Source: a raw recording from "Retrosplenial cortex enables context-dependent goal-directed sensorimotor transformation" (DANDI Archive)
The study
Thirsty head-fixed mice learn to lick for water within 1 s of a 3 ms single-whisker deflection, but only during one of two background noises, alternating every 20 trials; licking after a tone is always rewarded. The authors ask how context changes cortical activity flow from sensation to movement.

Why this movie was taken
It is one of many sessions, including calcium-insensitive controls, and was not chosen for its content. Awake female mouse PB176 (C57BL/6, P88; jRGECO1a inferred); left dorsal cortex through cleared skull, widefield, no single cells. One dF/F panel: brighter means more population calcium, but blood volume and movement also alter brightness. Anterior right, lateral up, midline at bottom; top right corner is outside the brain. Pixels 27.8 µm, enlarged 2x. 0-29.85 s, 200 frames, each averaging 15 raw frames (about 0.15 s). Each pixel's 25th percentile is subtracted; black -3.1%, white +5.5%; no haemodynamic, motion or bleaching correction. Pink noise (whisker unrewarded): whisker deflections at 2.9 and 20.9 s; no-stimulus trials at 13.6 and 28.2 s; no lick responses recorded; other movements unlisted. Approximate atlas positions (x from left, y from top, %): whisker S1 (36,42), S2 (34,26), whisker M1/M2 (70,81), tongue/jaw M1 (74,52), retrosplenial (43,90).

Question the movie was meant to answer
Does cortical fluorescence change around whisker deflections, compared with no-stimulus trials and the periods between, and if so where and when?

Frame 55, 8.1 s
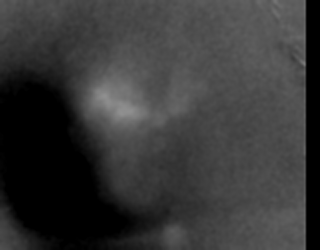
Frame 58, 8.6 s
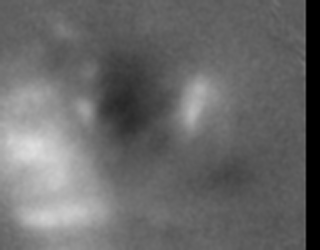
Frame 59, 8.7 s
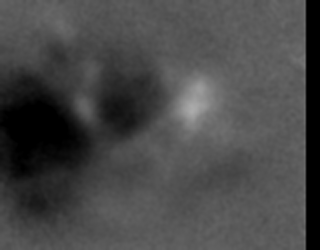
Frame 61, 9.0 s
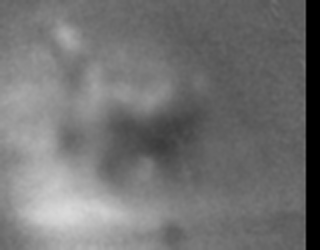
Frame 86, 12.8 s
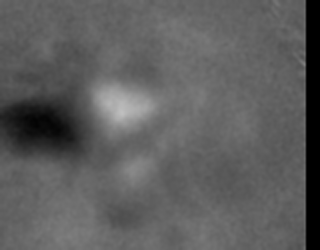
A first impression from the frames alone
Fast posterior pause-rebound bouts whose size constrains their true rate. Seen: posterior cortex alternates between below-range lows and strong highs around 8.1-8.7 s (about every 0.3 s) and 12.9-13.5 s (about every 0.45 s), with steps of 6-8% or more. The notes leave 2.2, 3.3, 4.5 and 5 Hz open. Inference: averaging over 0.15 s keeps about 83% of a 2.2 Hz sinusoid, 64% at 3.3 Hz, 41% at 4.4 Hz and 30% at 5 Hz. If the later bout were really 4.4 Hz, an 8% swing would need an underlying swing near 20%, before allowing for indicator decay. So either the rhythm is slower than the awake visual oscillation near 5 Hz, or synchrony is extreme. Breathing or blood pulsation could also alias.

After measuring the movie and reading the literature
Visual cortex repeatedly falls dark and rebounds
In one 30 s recording of one resting mouse (and no other of six recordings), the back of the cortex, probably visual areas, dimmed and rebounded several times within two seconds; this is most likely neural, but the averaged frames cannot show whether it is the known 3-6 Hz visual rhythm or a chance cluster of irregular pauses.

In one of six movies, with no lick responses, the back of the cortex does something abrupt. At 8.1 s a posterior block, probably visual cortex, drops below the display range, recovers in the next 0.15 s frame, drops again, rises to +3%, falls and rebounds; weaker dips continue to about 10 s. A second, two-cycle episode runs from 12.9 to 13.5 s. Steps of about 6-7% are lower bounds because most lows are clipped. A separate medial strip, consistent with retrosplenial cortex, follows at 0.42 of the amplitude; barrel and auditory cortex show 0.16 and the corner outside the brain 0.02.

Six one-frame falls that rebound were counted here and none in five other movies, including another session of this mouse. Clipping this movie to the others' display ranges leaves the alternation at 2.55-3.45%, against 0.39-1.36% in them. PB177 shows one single-frame blackout and two longer ones, all weaker. A tdTomato movie has dark frames too, but with vessel outlines and no fast rebound. Neural calcium is therefore much likelier than blood or movement, although no correction was applied.

Rhythm is not shown. Intervals stretch from 0.3 to 0.45 s and no one frequency fits the first bout. Averaging to 0.15 s makes 2.2 and 4.4 Hz indistinguishable as sinusoids, and simulated irregular pauses produce an equal run of reversals in 9-73% of clips, depending on their rate. Averaging and excerpting could thus have made sparse pauses look like a rhythm, though not have made the swings themselves. In the same simulation 4-5 Hz never gave the run; with burst fits this leans weakly towards slower events. The first reader's arithmetic holds, but its either/or omits irregular pauses. With the 150 ms cellular half-decay of this line, the swings need a silent floor 6-9% below baseline: near-silence, but not implausible. A slower decay would demand more.

My reading, at about even odds, is the known 3-6 Hz visual state or a slow variant; irregular pauses are the main rival. Nearest is PMC12894671: spontaneous 5 Hz V1 bouts, with retrosplenial but not barrel or motor bouts, and population hyperpolarisation in each cycle. LFP and widefield calcium work describe the same band. What is left as new is small: two possibly slower bouts seen in calcium.

The source paper, in the passages read, does not report this. The 100 Hz frames with pupil and face video would settle rate and cause; neither was available here.

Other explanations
1. Irregular large visual-cortex pauses and rebounds without a true rhythm (about 35%). For: drifting intervals; single pauses here (frames 179, 187) and in PB177 frame 68; simulated irregular pauses give the run in 9-73% of clips. Against: six one-frame pauses are clustered, four within 1.5 s, in an otherwise sparse clip. Raw frames would decide.
2. Epileptiform or spike-wave activity (about 6%). For: large, synchronous, fast, rare. Against: positive peaks below about 4% in the bouts, less than the >10% dF/F of reported interictal events; the dominant feature is the low. No electrical recording.
3. Visual drive from light changes, blink or eye movement (about 5%). For: visual areas. Against: no event listed. Untested.
4. Heartbeat, breathing, blood volume or motion (about 4%). For: no correction; breathing could alias; auditory, M2 and corner correlate during the bout (r 0.84, 0.78, 0.45), though with slopes 0.16, 0.09, 0.02 (scatter or a small global term). Against: >=6% reversals in 0.15 s, area-shaped, no vessel or edge outline; averaging keeps only 10-21% of an 8-12 Hz heartbeat; tdTomato index at most 0.71. Breathing-entrained neural activity is not excluded.

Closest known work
NEAREST: PMC12894671 (opened): spontaneous and evoked 5 Hz bouts in V1 with co-occurring RSC bouts, awake head-fixed mice, widefield voltage imaging with haemodynamic correction. Same: place, bouts, strong down-phase, little elsewhere. Differs: voltage, faster, shorter (median 0.54 s), RSC analysis mainly of evoked bouts. Left as new: only a calcium view of possibly slower bouts, n=2 in one clip.
PMC6367010 (opened): 3-6 Hz as the most prominent waking V1 rhythm; LFP and units.
PMC7758730 (opened): 3-6 Hz widefield GCaMP power rises with disengagement; band power, described as global.
PMC8018737 (abstract only): familiarity-induced 5 Hz V1 oscillations, patch-clamp.
PMC10790627 (abstract only): 4-8 Hz synchrony of V1 and higher visual areas.
PMC6181368 (opened): GP8.20 decay; no such rhythm in the passages read.
PMC5604087 (opened): interictal-like events in GCaMP6 lines, rival.

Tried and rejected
Vessel/edge/motion origin and tdTomato dark frames as a counterpart. Single-frequency fit to the first bout (R2 0.37). Surrogate tests as proof of rhythm: rejected because irregular pauses also give the run. Burst trains to choose an alias: only the later bout discriminates. An equal bout in five other movies: none, not explained by their display ranges. A check discarded (rescaled array). Depth of the lows is not measurable because of clipping.

